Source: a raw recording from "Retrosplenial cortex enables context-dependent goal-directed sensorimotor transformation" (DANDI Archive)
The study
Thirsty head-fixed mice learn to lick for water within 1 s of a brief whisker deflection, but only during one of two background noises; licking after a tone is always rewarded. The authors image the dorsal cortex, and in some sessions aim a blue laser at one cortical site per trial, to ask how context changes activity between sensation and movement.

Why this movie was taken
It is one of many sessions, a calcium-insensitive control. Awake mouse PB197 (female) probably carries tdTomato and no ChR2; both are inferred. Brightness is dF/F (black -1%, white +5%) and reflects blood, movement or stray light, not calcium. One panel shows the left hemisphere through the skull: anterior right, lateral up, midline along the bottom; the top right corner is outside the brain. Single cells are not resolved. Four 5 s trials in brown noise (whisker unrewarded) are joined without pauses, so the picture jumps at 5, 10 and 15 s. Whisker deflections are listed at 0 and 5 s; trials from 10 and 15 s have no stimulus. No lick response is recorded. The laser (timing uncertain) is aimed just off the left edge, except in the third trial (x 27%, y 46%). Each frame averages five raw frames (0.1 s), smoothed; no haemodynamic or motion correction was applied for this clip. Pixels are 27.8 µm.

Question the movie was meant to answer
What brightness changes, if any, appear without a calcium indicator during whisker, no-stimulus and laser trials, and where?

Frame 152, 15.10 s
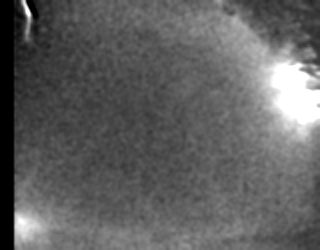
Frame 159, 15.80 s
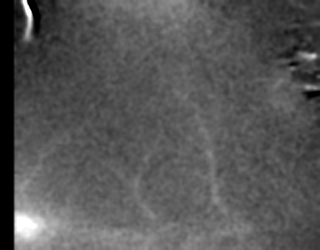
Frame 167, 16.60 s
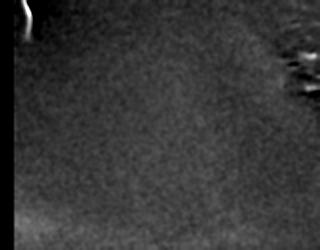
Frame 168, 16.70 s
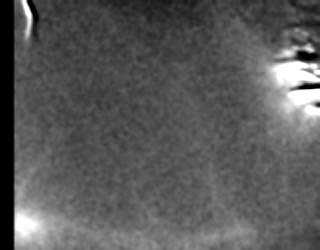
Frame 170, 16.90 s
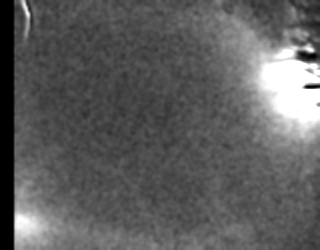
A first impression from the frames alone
Curved vessel line seems to lag the long one, both in brightening and in fading, in two episodes. Frames: in the first episode the long line is visible alone at 14.2, 14.7 and 15.3 s, and the curved line is clear by 15.8 s. At 16.4 s the curved line is still visible while the long one has weakened. In the second episode the long line is strong at 18.1 s with the curved one faint, both are strong at 18.7 s, and by 19.3-19.4 s the curved line is relatively better preserved while the upper part of the long line has gone. Inference: a uniform change in light over dark vessels should change both lines together, so a repeated order suggests that two draining veins empty and refill at different times. Counter-evidence: the curved line dips at 15.9 s while the long one stays strong, a trial boundary at 15 s splits the first episode, and contrast is low. Direction-dependent displacement could also favour one line and then the other.

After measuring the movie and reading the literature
Two surface veins brighten almost, not exactly, together
Two vein-like lines on a mouse's brain brighten and fade nearly together; one tends to trail by about 0.1 to 0.2 s in this clip, but the delay varies, is not significant in the mouse's other two recordings, and its cause cannot be settled here.

The claimed order holds in only 1 of the 4 rises and fades described, and the tests that could show its cause, registration of raw data and a haemoglobin channel, could not be run. This is a control cortex in which brightness reports blood, movement or light. Two branching lines run toward the midline and reappear at matching positions in two other movies of this mouse. They look like draining veins; that is inference.

I traced both lines and subtracted their flanks. They mostly change together: correlation is 0.80 at zero lag and 0.82 at the best lag. The curved line trails by 0.17 s over the clip, more than matched noise gives (p=0.006). All 4 of 4 trials are positive, but range from 0.08 to 0.65 s, and 2 of 4 are significant. The result also leans on trial 3: without it the lag is 0.02 s.

In the first episode the lines rise together and the curved one fades about 0.4 s later, which is clear. In the second the rise differs by 0.09 s with overlapping intervals and the fade not at all. 'Long alone until 15.3 s' fails, because the lines are equal at frame 145.

I first put the lag down to movement. A control withdrew that. Regressing out movement markers reduces the lag, but scrambled or shifted markers do nearly as well, and only 1 of 5 sets does better than placebo. Windows between the largest marker steps keep 0.16 s. Movement is visible at frame 13, where two lines step within 0.1 s, so it contributes somewhere; it is not shown to cause the lag.

In the two other movies of this mouse the lag is 0.06 and 0.03 s, neither significant. The sign is the same in 10 of 12 windows, median 0.09 s, about one movie frame or less, and those windows are not independent. One other mouse, with analogous veins, gives 0.01 s. Nothing here extends beyond one mouse.

Processing: averaging over 0.1 s (0.15 s in 16214333) limits timing but treats both lines alike; subtracting a constant per pixel cannot create a lag; lags were computed within trials, so the splice at 15 s is avoided; black clipping was at most 2% in sampled frames. Without raw registration, movement remains possible. Choosing 20 s from a 20-minute session, and still frames within it, could exaggerate the order.

Searched passages of the source paper report no vein timing. The nearest opened paper, PMC11931294, shows early blood loss in draining veins at locomotion onset, not offsets between neighbours.

Verdict: a small, variable lag is seen in this clip; a repeated emptying and refilling order is not shown, and the cause is open.

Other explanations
1. Small true timing difference between two draining veins (about 30%). For: p=0.006 in this clip; lag survives step-free windows; 10 of 12 windows positive. Against: size varies 8-fold, 0 of 2 other movies significant, only 1 of 4 described edges.
2. Movement, tilt or focus changing the two lines unequally (about 35%). For: frame 13 step; the edge marker beats placebo. Against: 4 of 5 regressor sets do not; step-free windows keep the lag.
3. Noise and different slow drifts, with chosen frames (about 30%). For: matched-noise nulls not exceeded in two movies; lag hinges on trial 3; few independent fluctuations per 5 s trial. Against: p=0.006, frame 165.
4. Uniform light change alone (about 5%): flank tissue lags only 0.03 s, and a common scaling cannot reverse the line order as at frame 165; regressing out tissue leaves 0.06 s but is no better than placebo (16%).
Laser light: timing uncertain, untested.

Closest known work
PMC11931294 (opened in passages), the nearest: in awake mice, locomotion gives an early HbT fall in large draining veins beside the sagittal sinus, before the rise in whisker-region vessels. Same: midline draining veins change during behaviour, and vessel classes differ in timing. Differs: spectroscopy of HbT, 2343 events, vessel classes and not two neighbouring draining veins. Left as new, if real: a 0.1-0.2 s offset between two such veins.

PMC12119086 (opened in passages): calcium-insensitive GFP rises about 1% at locomotion onset, inversely with vessel cross-section, sometimes in vessel-like patterns. Differs: mostly two-photon, no vein-to-vein lag.

PMC4181491 (abstract opening only, not opened): most dural vessels constrict during locomotion; no paired draining-vein timing.

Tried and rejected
Movement regression as proof of artefact: withdrawn, because placebo regressors shrink the lag similarly. It recovers injected lags of 0.2 and 0.4 s as 0.18 and 0.39 s in a synthetic pair, but that control had no unequal drift and so did not test specificity.
In the other movies, regression also fails to show movement: 0 of 5 sets in each beats placebo.
Other results that disagree: difference-regression leaves 0.10 s overall and removes trial 1; symmetric-amplitude regressions on markers leave 0.38 s in trial 3 and 0.09-0.13 s in trial 4, while raw-contrast level regression leaves 0.02 s in trial 3; antisymmetric regression gives 0.01 s overall yet 0.63 s in trial 1, and recovers only 0.10 +- 0.09 of 0.20 s.
One 7.5 s quarter of 16214333 gave 0.15 s, p=0.016, uncorrected.
Spatial bootstrap alone is not a test of lag in time. Upper-to-lower lag along the long line is 0.01 s, so no travelling front. Long-to-posterior line lag is -0.01 s. A check failed on a typing error and was rerun as a check.

